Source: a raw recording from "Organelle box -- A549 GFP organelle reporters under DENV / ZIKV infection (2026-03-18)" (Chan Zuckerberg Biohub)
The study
Live A549 human lung adenocarcinoma cells, each well carrying one of six GFP-tagged organelle markers, were imaged every 6 h on a spinning-disk confocal in dengue-infected, Zika-infected and two uninfected wells. The collection records organelles and label-free cell appearance over time in these conditions.

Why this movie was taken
It is one of 9 fields from the dengue well C5 with the ATP1B3 marker; Zika (D5) and uninfected (A5, B5) fields share its layout and fixed contrast. Nobody chose it for what it shows. Left: GFP-tagged ATP1B3, a plasma membrane marker, as a maximum projection that may not span the cells' whole depth; gamma 0.7, and the brightest parts can saturate. Right: one plane of label-free phase, reconstructed from brightfield. There are only 4 frames, at 0, 6, 12 and 18 h after the first; filming began a few hours after virus was added, dose not given. Scale 0.353 µm per pixel. No channel reports which cells are infected. Cells can move, divide or detach unseen between frames; bleaching, drift and focus are uncorrected. Fields of one well may overlap and are not independent replicates.

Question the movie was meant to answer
Do ATP1B3 distribution and brightness, and cell shape, number and appearance in phase, change over 18 h in the dengue well, and if so, how does this compare with uninfected and Zika wells?

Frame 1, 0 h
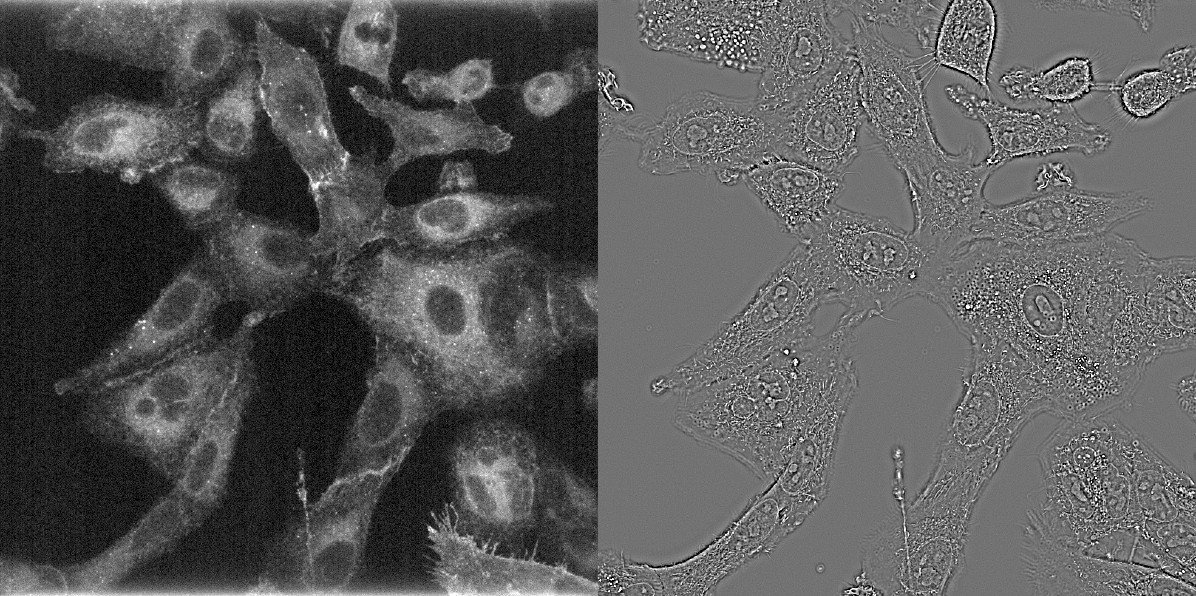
These are A549 cells, a lung epithelial cancer line, growing as a loose patch with open substrate around them. ATP1B3 is the β3 subunit of the Na,K-ATPase, the pump that exports three Na⁺ and imports two K⁺ per ATP. Its β subunit pairs with the catalytic α subunit in the ER and helps it mature and reach the surface. Dengue replicates on ER membranes and sends new virions out through the Golgi, so the experiment can ask whether infection disturbs this shared route, the cell surface or cell survival.

At this point, ATP1B3 marks thin contact lines between neighbours, spiky edge protrusions and a slender process, but much of it forms a haze around dark nuclei, with rims that suggest ER and nuclear envelope. That pool is probably protein in transit or made in excess, though membrane above and below the nucleus adds to a projection. Scattered puncta may be endosomes or lysosomes. Two cells, one at the left edge of the patch and one at the lower right, have several unequal nucleus-like voids, plausibly abnormal nuclei, which cancer lines often carry.

Most cells are spread, with clear nucleoli in phase; a few are compact and tethered by thin fibres, perhaps retracting or newly divided. Nothing here identifies infected cells, and hours-old infection would probably have changed little yet.

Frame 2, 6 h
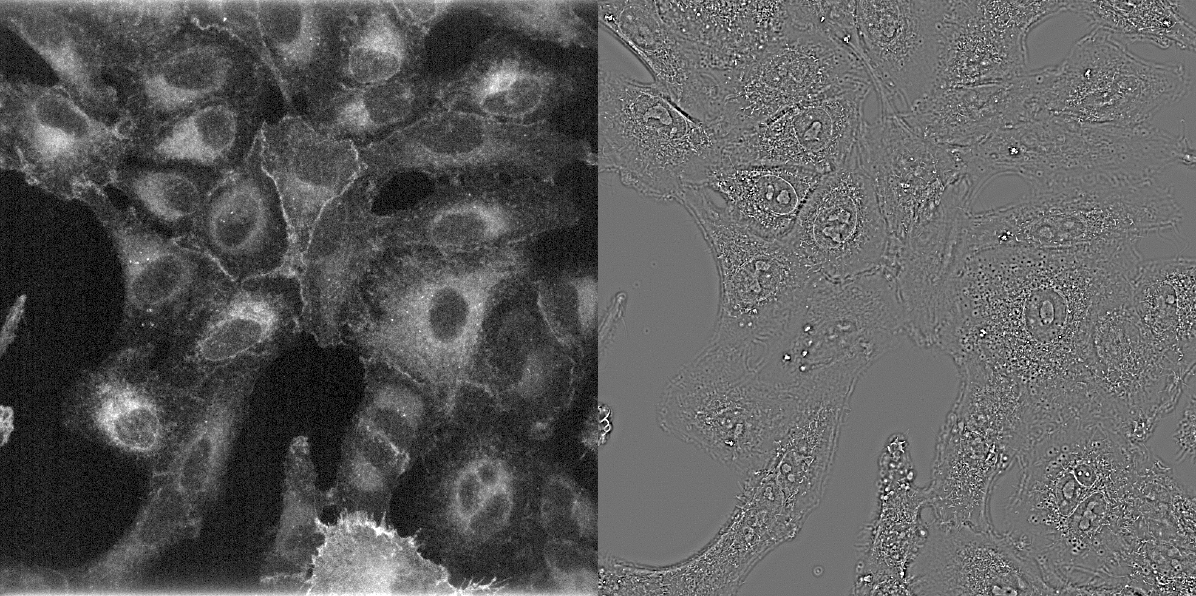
The cells are spreading and knitting into a more continuous sheet, the opposite of what widespread virus-induced damage would produce. Bare substrate has shrunk from about 39% to 23% of the field, and ATP1B3 now draws longer, sharper lines where neighbours meet. Much of this is probably lateral membrane brought together at new contacts, perhaps aided by adhesion of the kind shown for the β1 subunit in epithelia (PMC6770782); whether β3 does the same is not known from this movie. The compact, tethered cells are gone from their places and flatter cells lie there, so they probably spread, though migration or division could also explain it.

Several cells hold ATP1B3 in a one-sided cap against the nucleus, as some did at 0 h. This fits protein concentrated in ER or Golgi. Dengue remodels perinuclear ER, but uninfected fields contain the same kind of cap, so a cap alone is not a sign of infection.

The spiky, strongly labelled cell at the lower edge is probably the one seen there at 0 h, its front having crawled some 40 µm along the edge. It is thin in phase, so its brightness probably reflects high expression rather than rounding. The large, vesicle-rich cell has kept its position, and no wave of detachment or death is evident.

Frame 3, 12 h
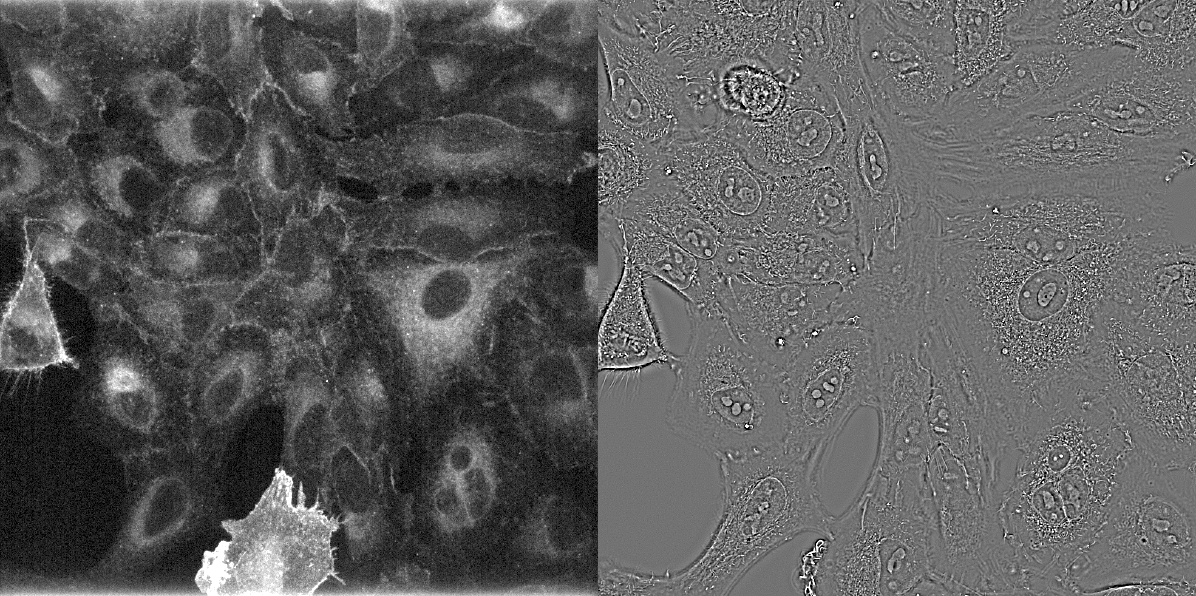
The cells keep moving and spreading until they have closed most of the open substrate. They now fill much of the lower gap, and the hole between two elongated cells is reduced to a row of slits crossed by ATP1B3-labelled bridges. Contacts rearrange too: the sharply outlined central cell is no longer recognisable there.

Near the open edge, one cell's broad perinuclear crescent, assuming it is the same cell, has tightened into a compact cap. Other cells show similar patches, probably Golgi-rich, though crowding could thicken cells and produce the same look.

A strongly labelled triangular cell at the left trails fine fibres over bare substrate, suggesting recent retraction. The bright lower cell, probably the same one, has shifted left, beside a compact, bright body that may be a retracting or dying cell. Another rounded cell in phase shows no strong ATP1B3 signal and could be mitotic or dying. The multi-void cell persists, and the sheet shows no widespread damage attributable to dengue.

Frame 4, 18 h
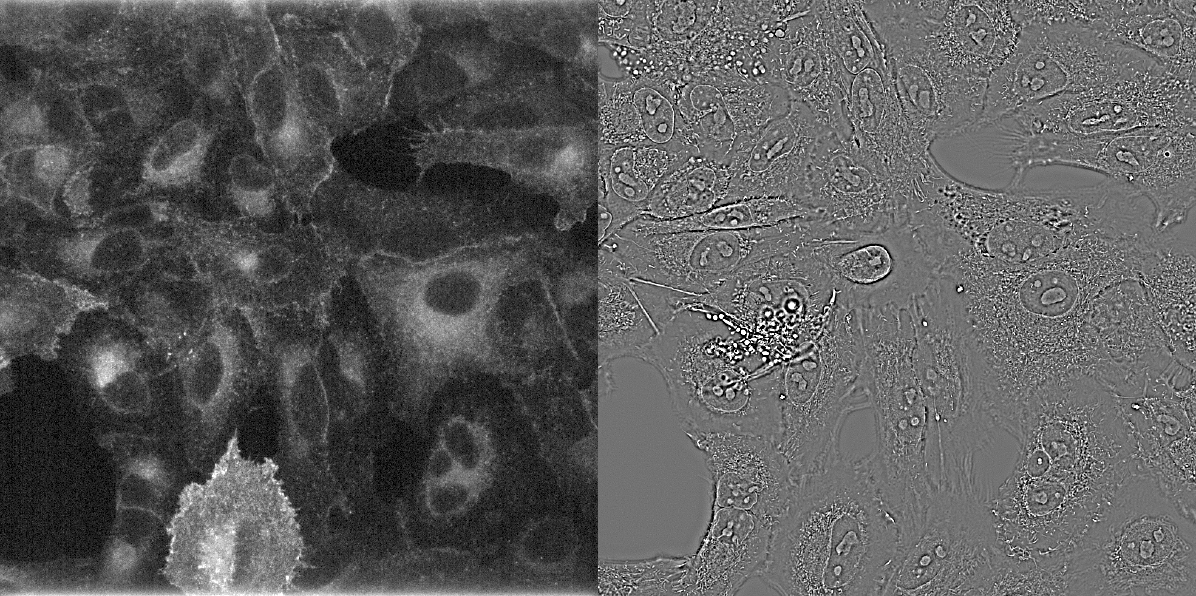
ATP1B3 signal now drops across most of the sheet, although the cells stay attached and cover as much substrate as before. In cell-covered areas it is about 10% lower than at 12 h and 20% lower than at 0 h, and the haze around nuclei has faded most. Three uninfected fields filmed the same way lost under 5% over 18 h, so bleaching or crowding alone is a poor explanation. A second dengue field and a Zika field fell by about a quarter. This fits lower synthesis of host proteins, since flaviviruses repress host translation and dengue does so in A549 (PMC5225315), but focus or another difference between wells remains possible.

The cell below the slits shows it best: its perinuclear ATP1B3 has almost gone, while vacuoles have appeared around its nucleus, perhaps swollen ER or endosomes in a stressed cell. Along its border the slits have reopened into gaps of roughly 1,000 µm², where the cell above ends in fine ATP1B3-labelled fibres, as expected if it pulled back from its bridges.

At the left open edge, two nuclei share a sharp ATP1B3 contact where one cell probably lay at 12 h, plausibly daughters of an unseen division. The triangular cell, if the same one, has flattened, which adds to its dimming. Refractile vesicles and fibres with only a few ATP1B3 puncta lie over nearby cells, probably remains of a dying cell or debris. A compact oval body about 20 µm long, holding a nucleus, may be a cell rounding up. No channel shows which cells are infected, so none of these forms can be assigned to dengue singly.

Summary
A549 cells make ATP1B3, the β3 subunit of the Na,K-ATPase, in the ER. From there, it travels through the Golgi to the surface with the α subunit that pumps ions. ATP1B3 marked both ends of this route throughout: a perinuclear pool, probably ER and Golgi, and lines and spikes of plasma membrane. At 0 h the cells formed a loose patch with a few compact, tethered members. By 6 h they had spread and ATP1B3 traced longer contacts between neighbours; bare substrate fell from about 39% of the field at 0 h to 13% at 12 h. At 18 h one row of slits had reopened into gaps edged by retraction fibres, while two nuclei at the left edge shared a new contact, plausibly after division. ATP1B3 signal also faded across the sheet, mostly around nuclei and most clearly by 18 h, and one cell beside the gap lost its perinuclear pool as vacuoles appeared. Cell turnover stayed local: rounded or shrunken bodies at 12 h, and a vesicle cluster, probably cell remains, at 18 h. Migration, adhesion and contraction explain the remodelling without invoking virus; the fading is harder to explain that way.

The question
Yes for change, provisionally for the comparison. Spreading and gap filling are not specific to dengue: three uninfected fields and one Zika field filled in too. Perinuclear caps also occur in uninfected cells, and their one-sidedness did not differ clearly. Brightness did differ. From 0 to 18 h, ATP1B3 signal in cell-covered areas fell about 20% here, 25% in a second dengue field and 23% in a Zika field, but by under 5% in the three uninfected fields, which come from two wells. At 18 h the signal around hand-picked nuclei was about a third lower in the infected-well fields than in the uninfected ones. Phase texture also coarsened from 6 to 18 h in the dengue and Zika fields more than in the uninfected ones, with more vacuoles, most strongly in Zika; debris and focus contribute. There is only one dengue and one Zika well, infected cells are unmarked, and focus is uncorrected, so this is an association with infected wells and not proof of a viral effect. Death-like forms remained few, and cell number cannot be followed reliably across 6 h gaps.

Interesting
1. ATP1B3 fades in dengue- and Zika-well fields while the cells stay attached. Flaviviruses repress host translation, and dengue does so in A549 (PMC5225315), so reduced synthesis could drain the ER pool first; increased degradation is an alternative. Moderately sure of the pattern, unsure of the cause. Test: viral antigen staining in the same cells, surface and total ATP1B3 blots, puromycin labelling, and an unrelated GFP marker, with replicate wells.

2. The cell beside the reopened gap lost about half its perinuclear ATP1B3 between 12 and 18 h as vacuoles appeared around its nucleus. It may be an infected cell with swollen or reorganised ER; flaviviruses gather ER into perinuclear compartments in other cells (PMC10754076). Stress after retraction could do the same. Low confidence in the cause. Test: ER marker and viral antigen imaging every few minutes.

3. The brightest spiky cell (0 to 18 h, probably one cell) carries ATP1B3 largely at its surface, while dimmer neighbours hold more around the nucleus. High expression therefore need not mean ER retention; α-subunit supply or delivery may differ. Moderately sure of the pattern, unsure of the cause. Test: stain surface GFP without permeabilising, alongside α1 and ER/Golgi markers.

4. The multi-void cell at the lower right persists through 18 h, with nucleoli in more than one void in phase. It is probably multinucleated or has a lobed nucleus, from failed division or missegregation. Its presence at 0 h, and similar cells in uninfected fields, make a late viral effect unlikely. Fairly sure of the abnormality. Test: DNA and lamin staining.

